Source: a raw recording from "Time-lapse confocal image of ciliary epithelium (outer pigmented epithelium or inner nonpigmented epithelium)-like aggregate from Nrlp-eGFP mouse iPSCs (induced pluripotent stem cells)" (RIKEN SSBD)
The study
Mouse iPS cells were grown in 3D into optic cup-like aggregates or, with a GSK-3beta inhibitor from day 7, two-layered ciliary epithelium-like tissue. After day 10 they were cultured with the pigmented layer against a membrane filter. Lucifer yellow, which crosses gap junctions, was dripped on the filter's back.

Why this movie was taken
It is the control, a living optic cup-like aggregate (retinal pigment epithelium plus neural retina); there is one recording per tissue. Confocal, 20x; 12 frames 67.3 s apart, 0 to 740 s. Each frame shows one 320 µm field (0.83 µm/pixel) as a 3x3 grid. Panels 1-8 are depths 18.7 µm apart, scanned in turn; panel 1 is inferred to be nearest the glass (neural retina side), panel 8 nearest the filter or at it. Layer boundaries are unknown. Green, whitening when brightest, is taken to be Lucifer yellow, but eGFP or autofluorescence would share the channel. Panel 9 is transmitted light, averaged over depth and brightened. One fixed scale, gamma 0.4, lifts dim signal; the dimmest panels are near noise. Drift is uncorrected; dye-addition time and exact age are unknown.

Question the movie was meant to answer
Does dye applied at the pigmented side reach the other layer in control tissue over about 12 minutes?

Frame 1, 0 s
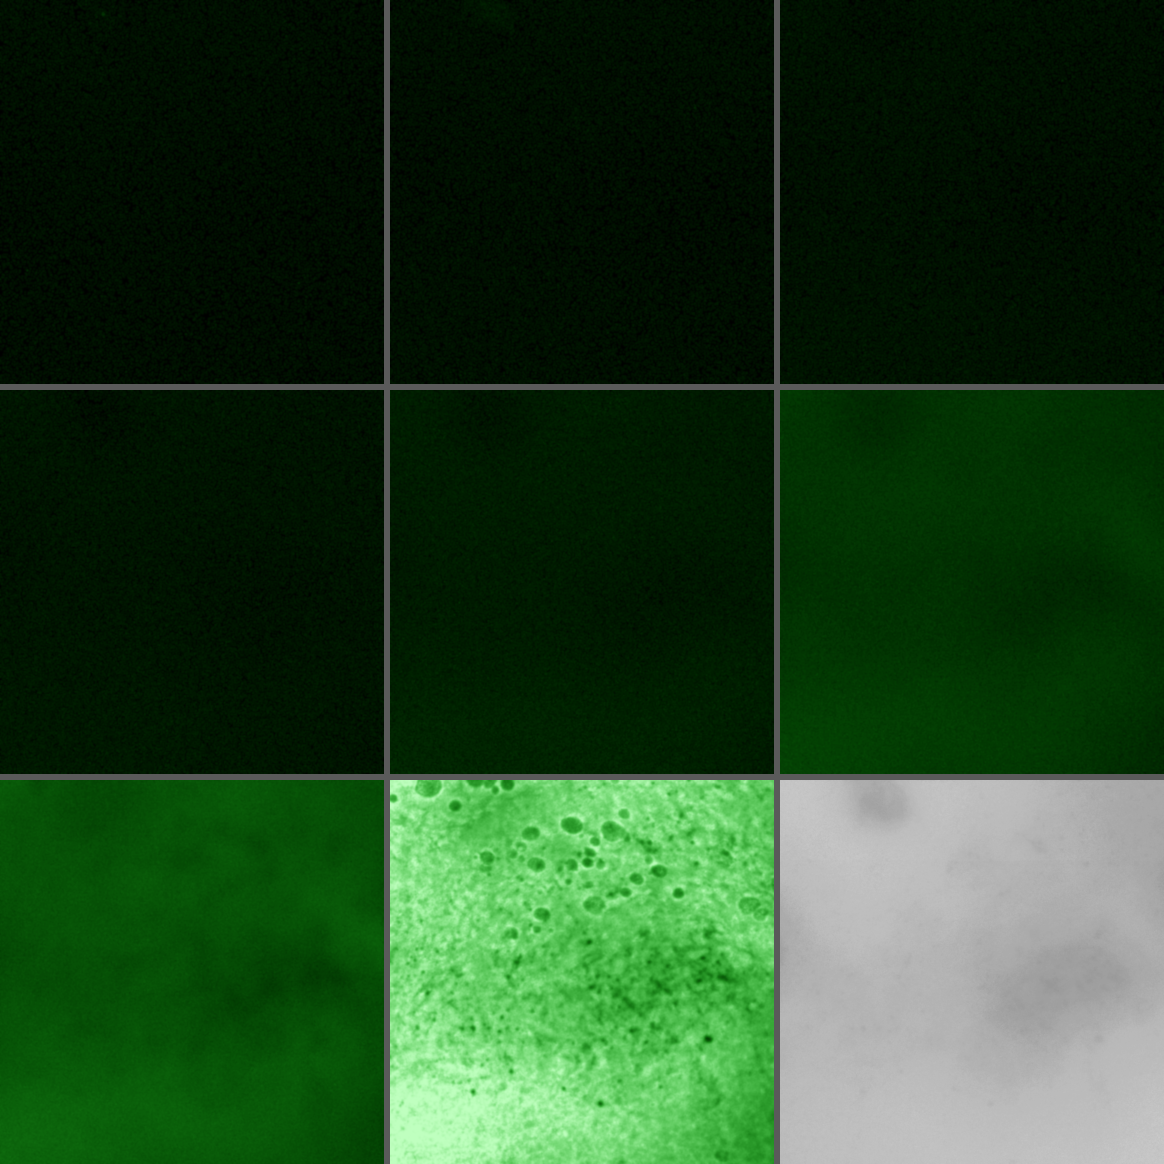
This living aggregate imitates the optic cup, with a pigmented epithelium facing the filter and a neural retina beyond it, toward the glass. In the eye, these layers meet apex to apex; tight junctions between mature pigment cells seal the route around them, while gap junctions couple cells mainly within each layer. Ciliary epithelium differs: its pigmented and non-pigmented layers are joined by gap junctions and work as a syncytium during aqueous humour secretion (PMC10051954). Lucifer yellow crosses intact membranes poorly but passes through gap junctions, so dye loaded from the pigmented side tests for such a pathway. This control should show little transfer if its layers are uncoupled and its barrier holds.

Dye has probably already reached the filter side, since the plane there is intensely bright. Rounded bodies there, about 8–20 µm across, stay darker than their surroundings, perhaps cells or vesicles excluding dye. Dark specks cluster where transmitted light is also reduced, consistent with pigment, though thick tissue could contribute. The planes beyond hold only a smooth haze without cell outlines, which could be out-of-focus light, fading to near noise toward the glass. One exception is a small dense body near the glass, which holds a bright spot about 5 µm wide and, one plane deeper, a fainter patch about 15 µm wide. With almost no haze around it, this is probably autofluorescence or some eGFP rather than transferred dye. Because depths are scanned in turn, the glass-side planes may predate the dye, so their darkness says nothing yet about coupling.

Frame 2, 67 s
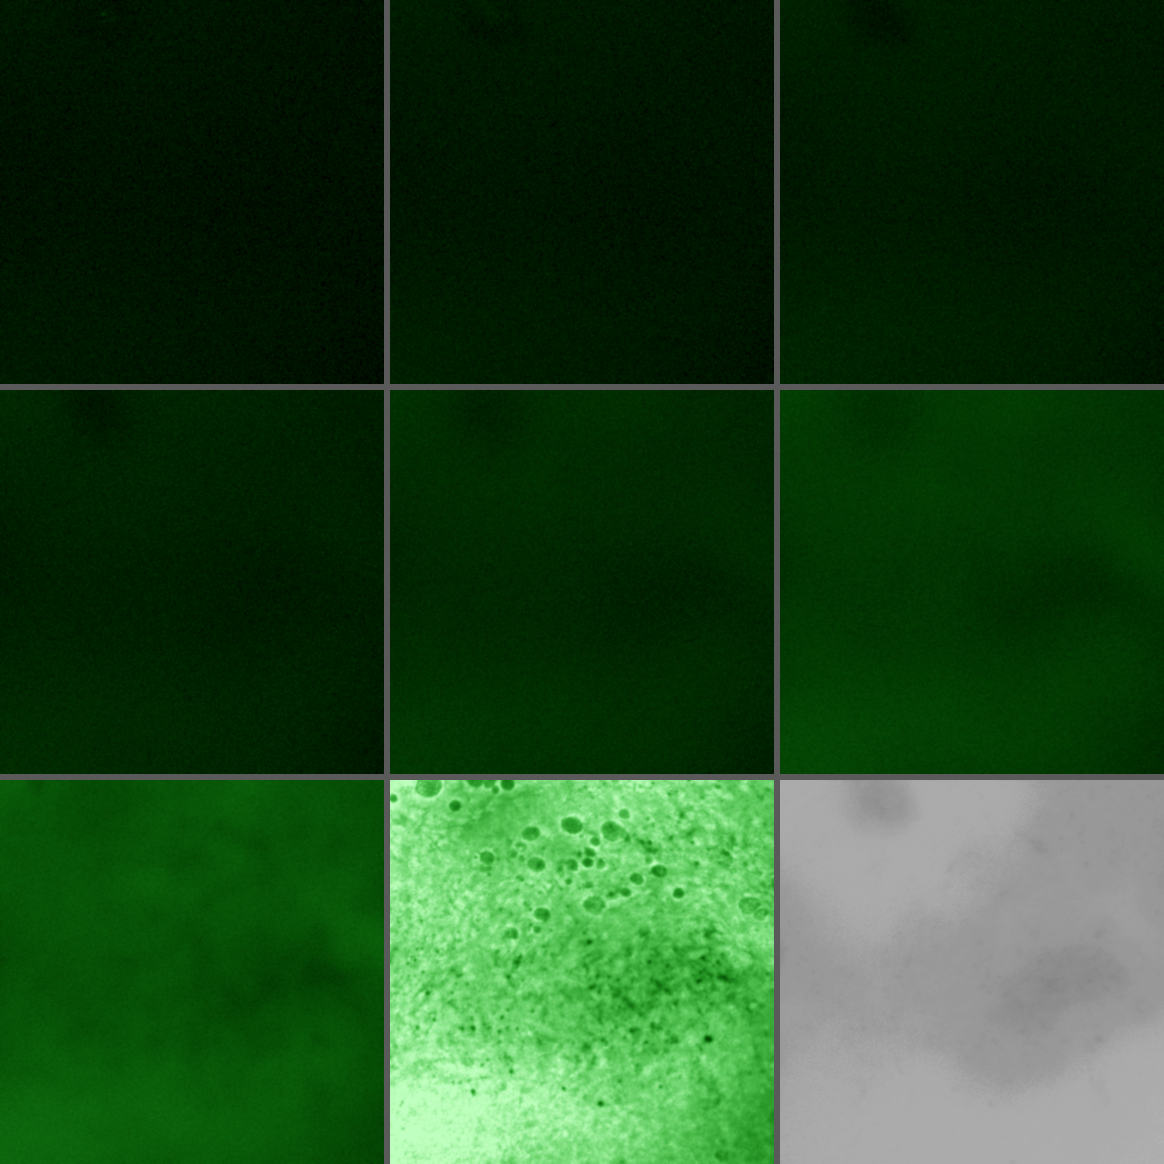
Dye probably reached the filter side partway through the first depth scan, so this is the first complete stack after loading. The five planes nearest the glass gain a faint signal, becoming about two and a half to three and a half times brighter than in the first stack; the sixth gains about 18%, and the two nearest the filter only 1–3%. That order suits planes scanned from the glass inward, with light from the dye rising as the middle planes were recorded and the first few close to a pre-dye baseline. Transmitted light also dims, as dripping liquid might cause.

The new signal shows no cell outlines. Its broad pattern resembles a blurred copy of the filter-side plane, and it dims over the dense tissue seen in transmitted light, as stray light from the dye reservoir would when tissue absorbs or scatters it. That is the likeliest source, although small dye molecules can diffuse tens of micrometres through fluid within seconds, so some extracellular dye is possible. The small body near the glass keeps its bright core inside a dark rim, and the core gains no more light than its surroundings, so it is not filling. The rounded bodies at the filter side also stay darker than their surroundings. No coupling into retinal-side cells is demonstrated yet.

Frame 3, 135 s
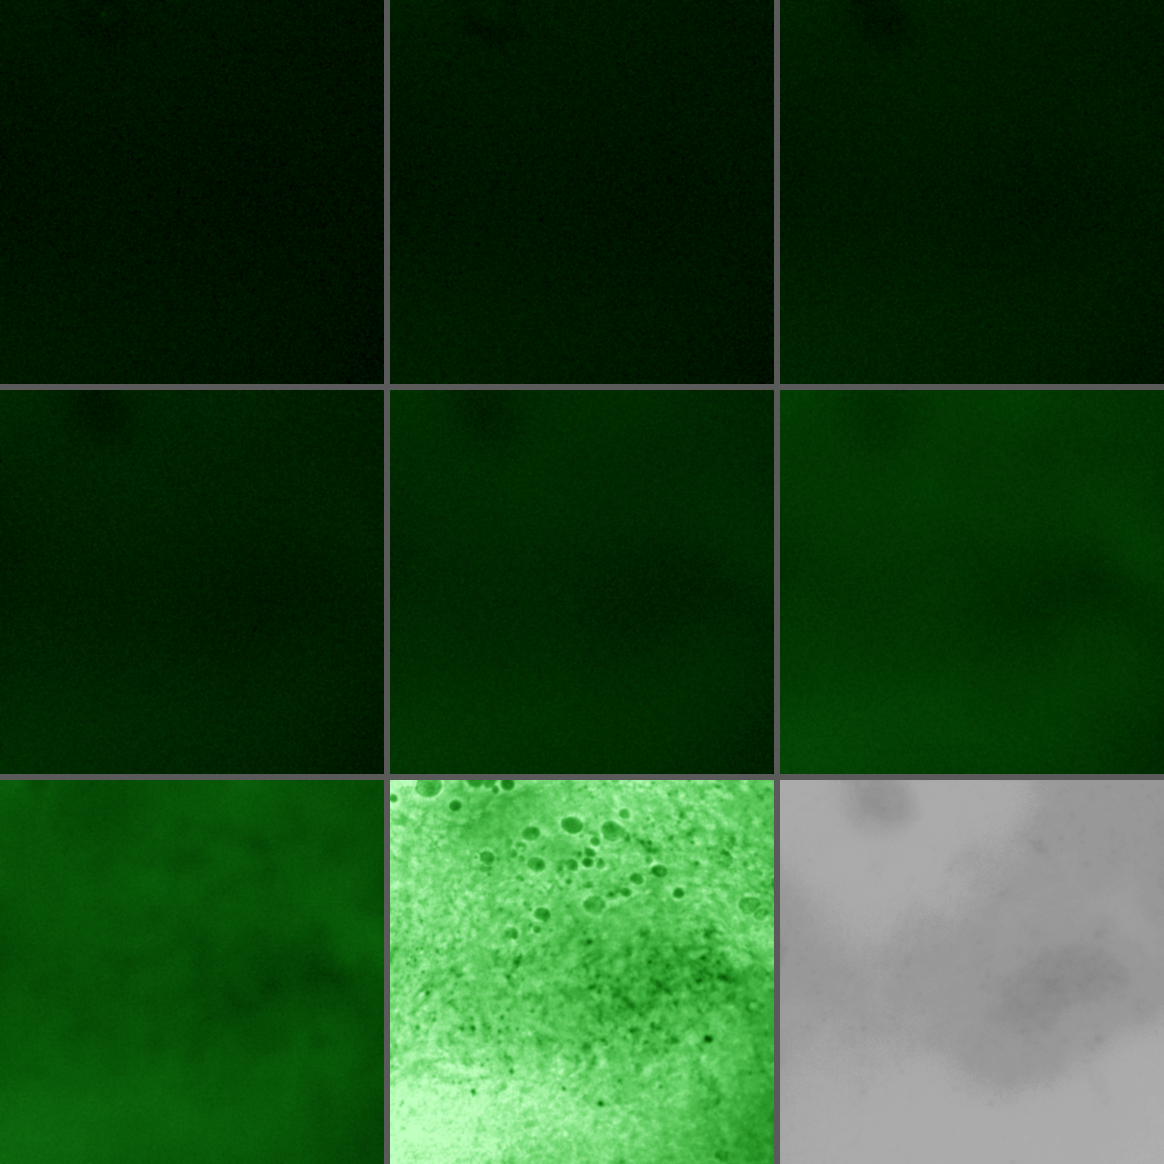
The layers show no detectable dye transfer over this interval. The faint signal that appeared beyond the filter side in the previous stack has levelled off rather than continuing to build, and the planes nearest the glass remain near noise, with no cell outlines emerging at any intermediate depth.

This plateau fits stray light from a stable dye reservoir better than progressive filling. Cells loading through gap junctions would be expected to brighten gradually and reveal their shapes, while dye accumulating in the spaces between them should flatten the gradient with depth. Neither is seen, although a steady extracellular gradient, with dye lost to the surrounding medium, or transfer below detection remains possible.

At the filter side, the rounded bodies keep their positions and stay darker than their surroundings. If they are cells or vesicles, their membranes are probably still excluding the dye; two minutes is too early to rule out slow coupling.

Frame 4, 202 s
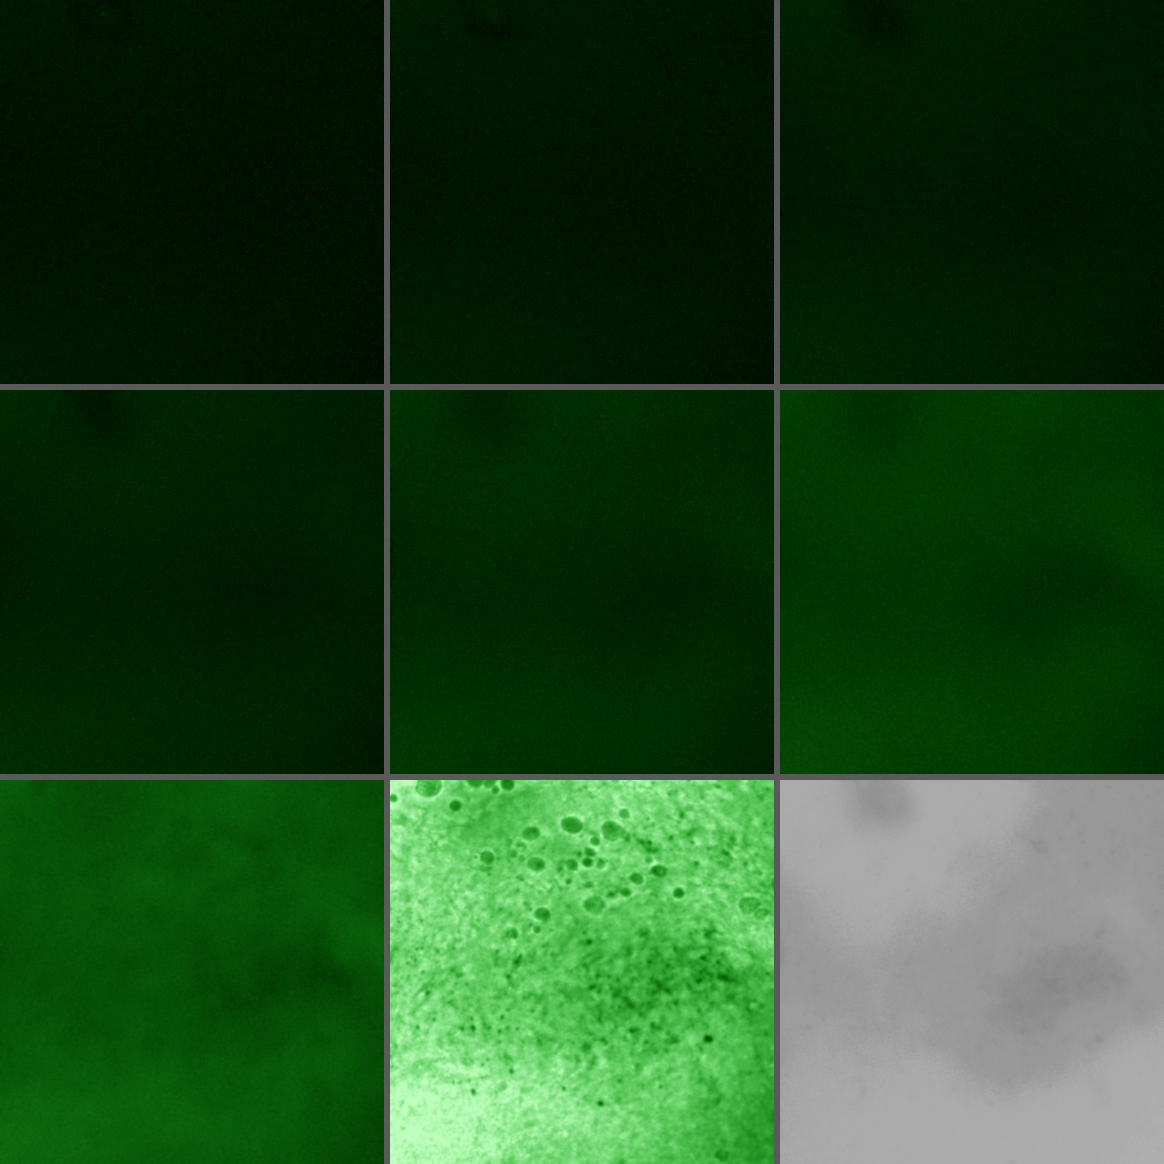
The control tissue shows no dye transfer toward the glass, but one small part of the filter side may have changed. The filter-side plane as a whole stays bright and the haze falls off with depth as before, without cell outlines. Beside a pair of rounded bodies, however, a cell-sized strip of about 100 µm² becomes some 5% brighter while its surroundings do not. Dye could be entering a single leaky cell or creeping into a narrow space under the filter; the change is too faint to say which. The rounded bodies hold their places and remain darker than the surrounding dye.

A small dense body seen in transmitted light stays darker than its surroundings through the intermediate planes, probably because it shades light coming from deeper dye. In the two planes nearest the glass it appears as a dark rim around a brighter core. That core was already bright before the haze appeared and has not grown brighter since the last stack, so autofluorescence or some eGFP is a better explanation than filling.

The absence of transfer argues against coupling between the layers only if pigmented cells took up dye in the first place. Lucifer yellow does not readily cross intact membranes, and no whole cell is clearly outlined by dye at the filter side, so lack of loading could probably produce the same picture as lack of junctions.

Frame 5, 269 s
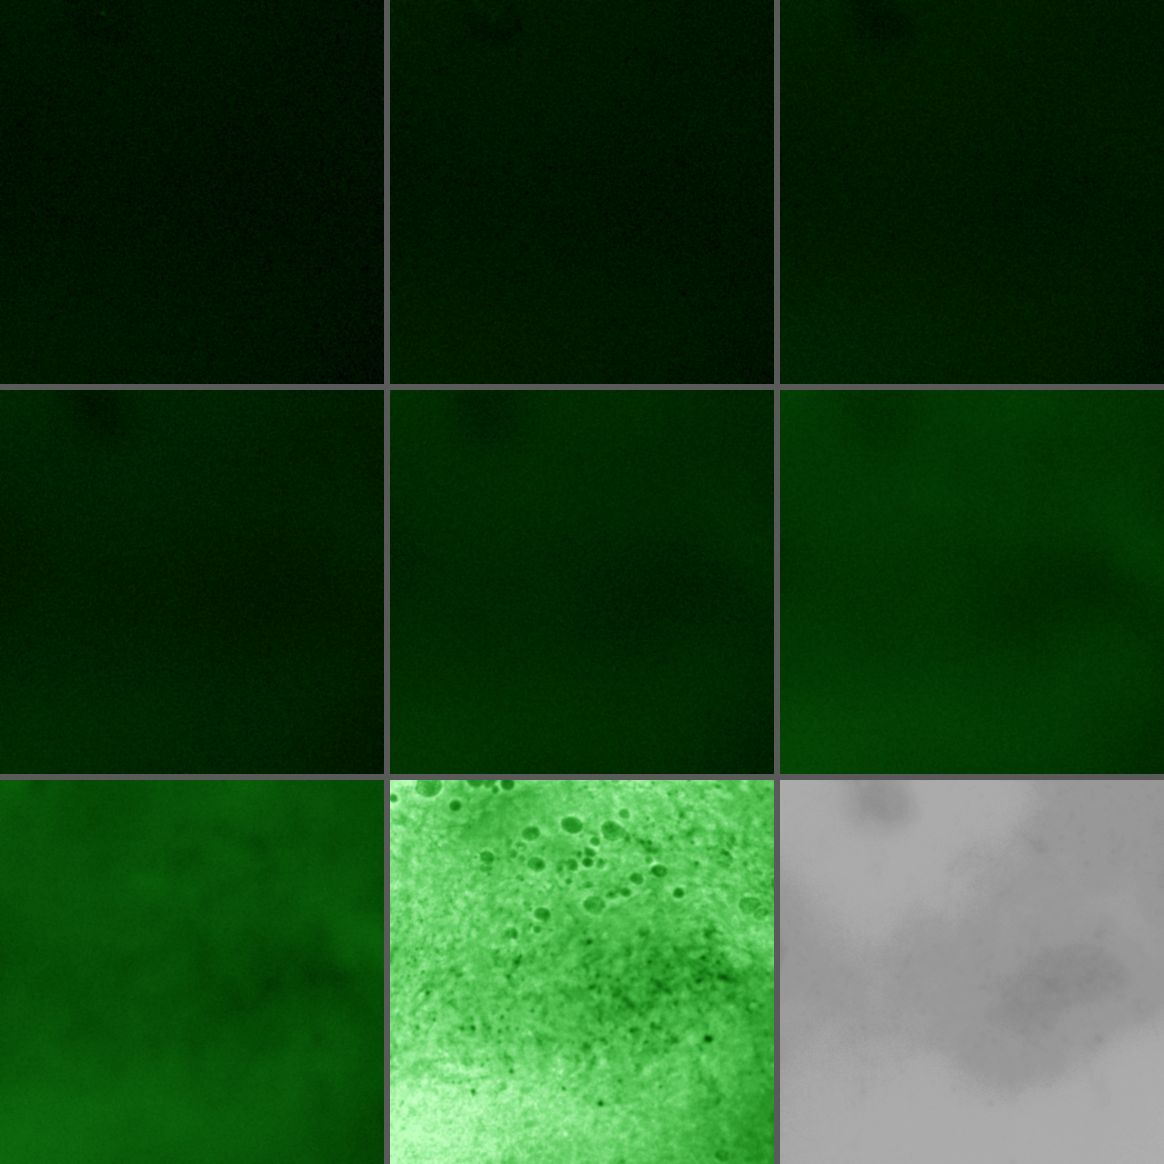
The two layers still show no detectable dye transfer, now more than three minutes after the first complete stack with dye. The filter-side plane dims by about 7%, its largest change so far, while the haze beyond it loses 1% or less and keeps its outline-free gradient, with planes nearest the glass near noise. Dye leaving the filter side for the retina should brighten the deeper planes, so bleaching, local dilution or a slight focus change explains the dimming better. In other well-coupled tissues, Lucifer yellow injected into one cell often reaches its neighbours within seconds to a few minutes. Continued absence therefore makes fast, extensive coupling less likely here, provided the pigmented cells were loaded, which remains unproven.

The rounded bodies at the filter side neither fill, swell nor burst, and the dark specks around them keep their pattern. If the bodies are membrane-bound, their membranes are probably intact and letting in little dye, but oil-like droplets or trapped bubbles would look equally stable, so they cannot by themselves serve as evidence of healthy, uncoupled cells.

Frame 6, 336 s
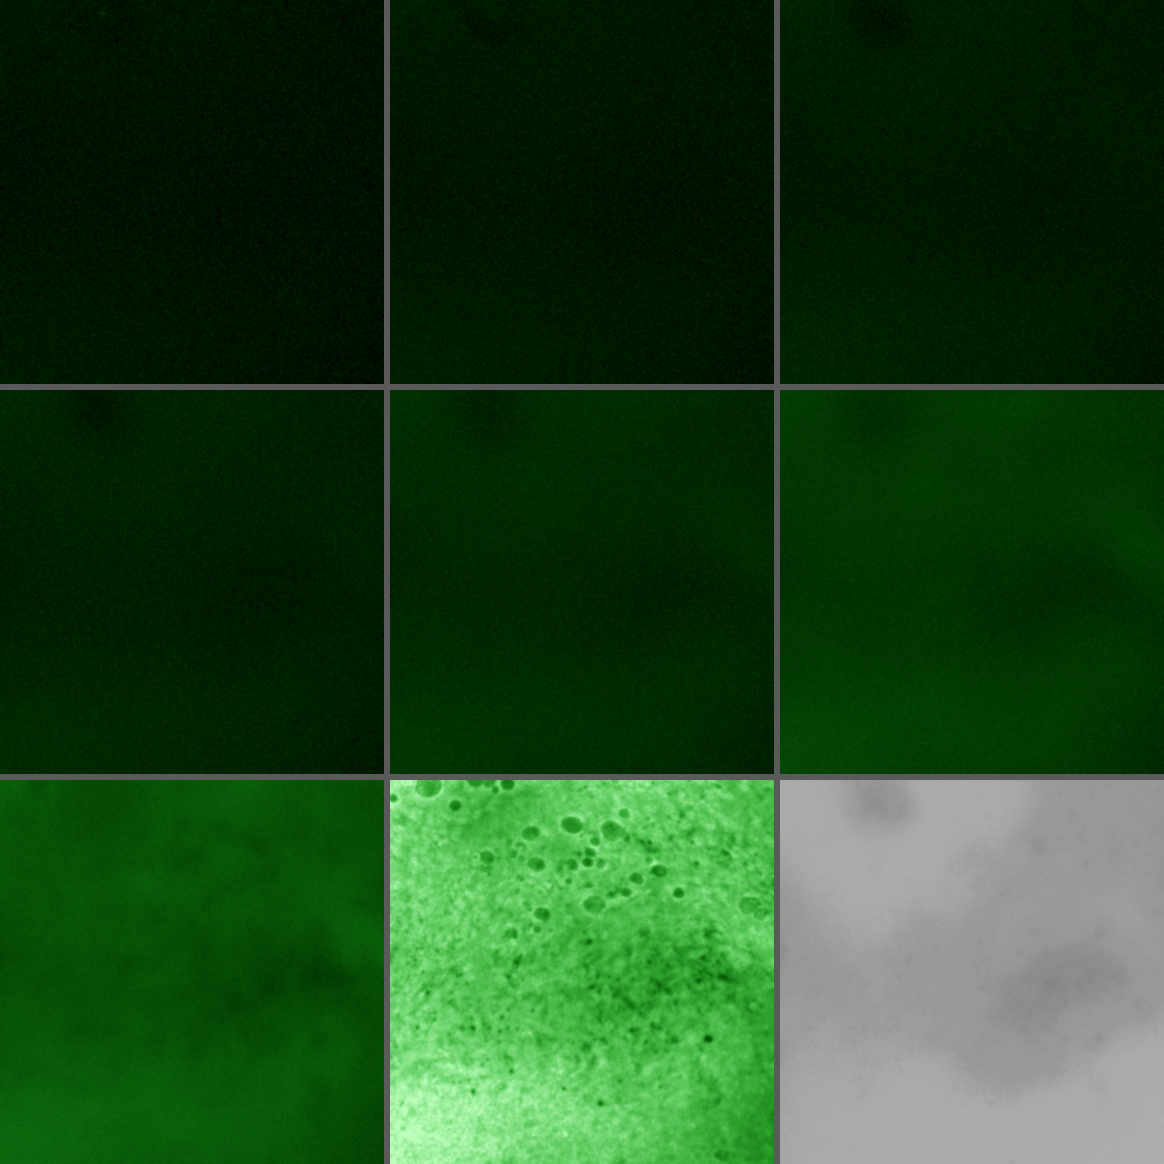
The control tissue shows no detectable dye transfer over this interval, so dye still appears confined to the filter side about four and a half minutes after the first complete stack with dye. The haze beyond it keeps the same steep fall with depth, no cell outlines appear, and the rounded bodies and dark specks keep their places.

This persistence also bears on leakage between cells. A molecule as small as Lucifer yellow, diffusing freely in water, should cross the roughly 130 µm imaged here in well under a minute, and in a few minutes at most through winding spaces between cells. A wide-open route would therefore probably have flattened the gradient by now, unless medium carried the dye away. Tight junctions between pigmented cells could be holding it back, but so could the filter itself if little dye has passed through it; these frames cannot separate the two.

